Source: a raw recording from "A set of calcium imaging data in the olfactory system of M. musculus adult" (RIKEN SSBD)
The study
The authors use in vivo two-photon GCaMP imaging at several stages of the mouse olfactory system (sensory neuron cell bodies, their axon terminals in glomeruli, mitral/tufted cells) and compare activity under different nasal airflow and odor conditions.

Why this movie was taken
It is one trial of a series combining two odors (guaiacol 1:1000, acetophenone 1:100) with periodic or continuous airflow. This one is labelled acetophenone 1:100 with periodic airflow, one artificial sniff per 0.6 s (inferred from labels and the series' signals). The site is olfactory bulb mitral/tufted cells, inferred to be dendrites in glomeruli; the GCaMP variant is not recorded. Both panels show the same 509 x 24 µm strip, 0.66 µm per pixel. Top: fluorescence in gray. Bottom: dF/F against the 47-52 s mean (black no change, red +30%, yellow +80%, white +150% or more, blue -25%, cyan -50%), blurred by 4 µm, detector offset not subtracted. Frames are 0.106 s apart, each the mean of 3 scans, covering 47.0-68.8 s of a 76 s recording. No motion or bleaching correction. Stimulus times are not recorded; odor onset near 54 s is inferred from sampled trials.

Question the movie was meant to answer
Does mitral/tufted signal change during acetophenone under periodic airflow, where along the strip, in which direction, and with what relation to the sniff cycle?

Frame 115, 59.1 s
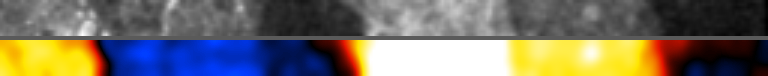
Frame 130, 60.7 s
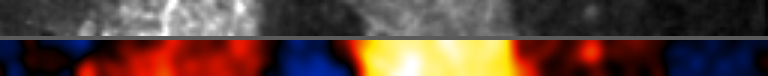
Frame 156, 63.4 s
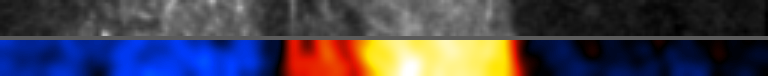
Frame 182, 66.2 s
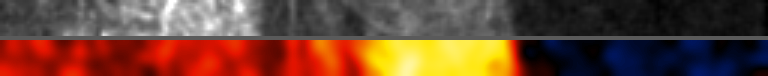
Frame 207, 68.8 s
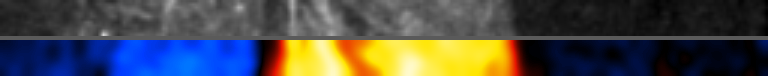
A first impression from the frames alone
Mitral/tufted calcium holds a plateau about 8 s after renewed odor drive ends. Seen: these tufts lose their large sniff peaks after 60.1 s but stay near their earlier odor trough level, about +100-130% at first and +73-119% at the end. Other odor-driven glomeruli fall within about a sniff. By the notes the plateau also occurs with continuous airflow. Known: GCaMP clearance lasts far less than 8 s, and prolonged glutamate release after odor has been reported in some glomeruli (PMC8059884). Inference: lasting receptor input, or a self-sustaining excitatory state among the tufted cells of one glomerulus, could hold it.

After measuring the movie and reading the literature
One glomerulus stays active long after the odor
After an acetophenone odor ends, the output-cell dendrites of one spot in a mouse's smell center keep more than half of their raised calcium for at least 7 seconds, while two neighbouring spots switch off in under a second; what keeps it active was not tested.

What cannot be tested here comes first: the cause. There is no odor trace, no sensory-axon imaging of this site and no block of input, and inverted and delayed sniff responses cannot be told apart in a steady rhythm.

Mitral and tufted cells send tuft dendrites into glomeruli, each fed by one receptor type. In this strip acetophenone, at about 54.5-60.3 s, drives three glomeruli with large sniff-locked peaks. When it ends, two fall to 10% or less of their last peak in about half a second. The third, at 240-340 µm, loses its large peaks but stays at its odor trough level and declines slowly, to 75% of its odor mean at 1 s and 55% at 7.4 s. The first reader's observation is confirmed as a slow decline, and the long form is in 3 of 3 acetophenone movies, one with continuous airflow. All come from one site.

An imaging cause is unlikely. Drift is 0.4 px or less in all six movies, and there is no black clipping. Frame averaging would blur peaks, not create a lasting level in one glomerulus. The same dendrites can lose a third of their rise in one tick, and the same glomerulus declines much faster after periodic guaiacol (tau 5-6 s) than after periodic acetophenone (24-28 s). Guaiacol with continuous airflow is intermediate (11 s), so airflow matters too.

Two results narrow the first account. The rule that other glomeruli stop within a sniff fails for guaiacol, where 350-425 µm also declines over 4-5 s. And the sniff rhythm is not lost: it returns at about a quarter to a half of its odor size, shifted by roughly half a cycle, in 4 of 4 periodic movies. The neighbour keeps its phase in the two acetophenone movies but is itself shifted in the two guaiacol ones while active. The shift thus seems to go with after-activity rather than with one glomerulus. Inhibition cutting into a tonic drive would explain it, but its size does not follow the tonic level (correlations -0.74, -0.90, 0.53, -0.16), which speaks against the simplest form.

Lasting sensory input is the leading cause (about 0.55), since slow, odor-dependent glutamate offsets are reported (PMC8059884). A self-sustained tufted-mitral state is possible (about 0.3); known long depolarisations are nearer 1.5 s (PMC12044044).

The nearest paper opened, PMC13066794, already reports post-odor activity over many seconds in these dendrites, mostly inverted. This is a new case of a known kind. What may be new is the phase shift, with a thin search and the source paper unread. Deciding tests: image the sensory terminals of this glomerulus, pause the airflow for one or two cycles during the after-activity, and vary odor duration.

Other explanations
1. Odor still arriving in the air. Against: the two other acetophenone-driven glomeruli stop in about 0.5 s, suppressed glomerulus 75-170 µm regains baseline sniff amplitude, the sniff phase is not that of the odor, and continuous clean flow does not speed the decline. For: an especially sensitive receptor could detect traces; slower decline in continuous guaiacol (51% against 22-28%) could mean poorer clearance. As sole cause about 0.1.
2. GCaMP clearance or saturation. Against: fast falls and peaks above the plateau, odor-dependent decline. A caution is that guaiacol starts from a lower odor mean (76 against 96) and has small sniff peaks. About 0.03.
3. Motion, bleaching, clipping or spill-over. Against: drift 0.4 px or less, no clipping. Spill-over from the left glomerulus (195-225 µm) cannot supply the rhythm: at 61 s in movie 140 its amplitude is 0.9 against 6.5 in this glomerulus. Later, when it reaches 19, some contribution at the left edge is possible. About 0.02.
4. Release from inhibition (OFF response). Against: activity continues from the odor trough with no new rise. A separate late rise is seen at 195-225 µm from about 63 s. About 0.05.

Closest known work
Nearest opened: PMC13066794 (passages read). Same: two-photon imaging of mitral/tufted dendrites in glomeruli, odor-specific activity for seconds to a minute after 5 s odors. Differs: there post-odor patterns are mostly inverted (ON glomeruli suppressed); here an ON glomerulus stays on. A word search for sniff and respiration in it returned no passage on them.
PMC8059884 (passages read): glutamate signals on mitral/tufted dendrites, some returning slowly to baseline after odor, differing by odor in one glomerulus, and tonic signals without respiratory coupling. A plausible input for this case. No post-odor phase shift in the passages read.
PMC12044044 (passages read): long-lasting tufted-to-mitral excitation, bursts about 1.5 s ex vivo; shorter.
PMC3578271 (passages read): OFF responses in juxtaglomerular neurons; different.
PMC5890244 (passages read): M72 glomerulus output, acetophenone among ligands; first sniff only, so does not bear on after-activity.
PMC3761593 (Patterson 2013, odor afterimage; could not be opened) and Matsumoto 2009 (persistent mitral discharge; seen only as a citation title): likely precedents, contents unchecked.
Left as new: at most the half-cycle sniff-phase shift during after-activity under externally set airflow.

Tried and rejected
Rejected: indicator lag, drift, clipping, a small bright subset of dendrites, odor in the air as sole cause. My earlier draft said that the adjacent glomerulus keeps its phase in general and gave one shift figure of 150-155 degrees; the first holds only for acetophenone (2 of 4 periodic movies), and the shift is about 135-180 degrees modulo one cycle. Proportional suppression of a tonic level was tested and not supported. Could not separate inversion from delay. Last searches were refused, so the novelty check on phase is thin.

Could processing have made it? Each frame averages 3 scans and there are about 5.7 frames per sniff; this blurs peaks but cannot shift one glomerulus and not its neighbour. Gray smoothing and the 8-bit gamma display affect amplitudes, and the detector offset makes dF/F a lower bound. No projection. The excerpt ends at 68.8 s of 76 s, so the duration is a lower limit and recovery is unseen.

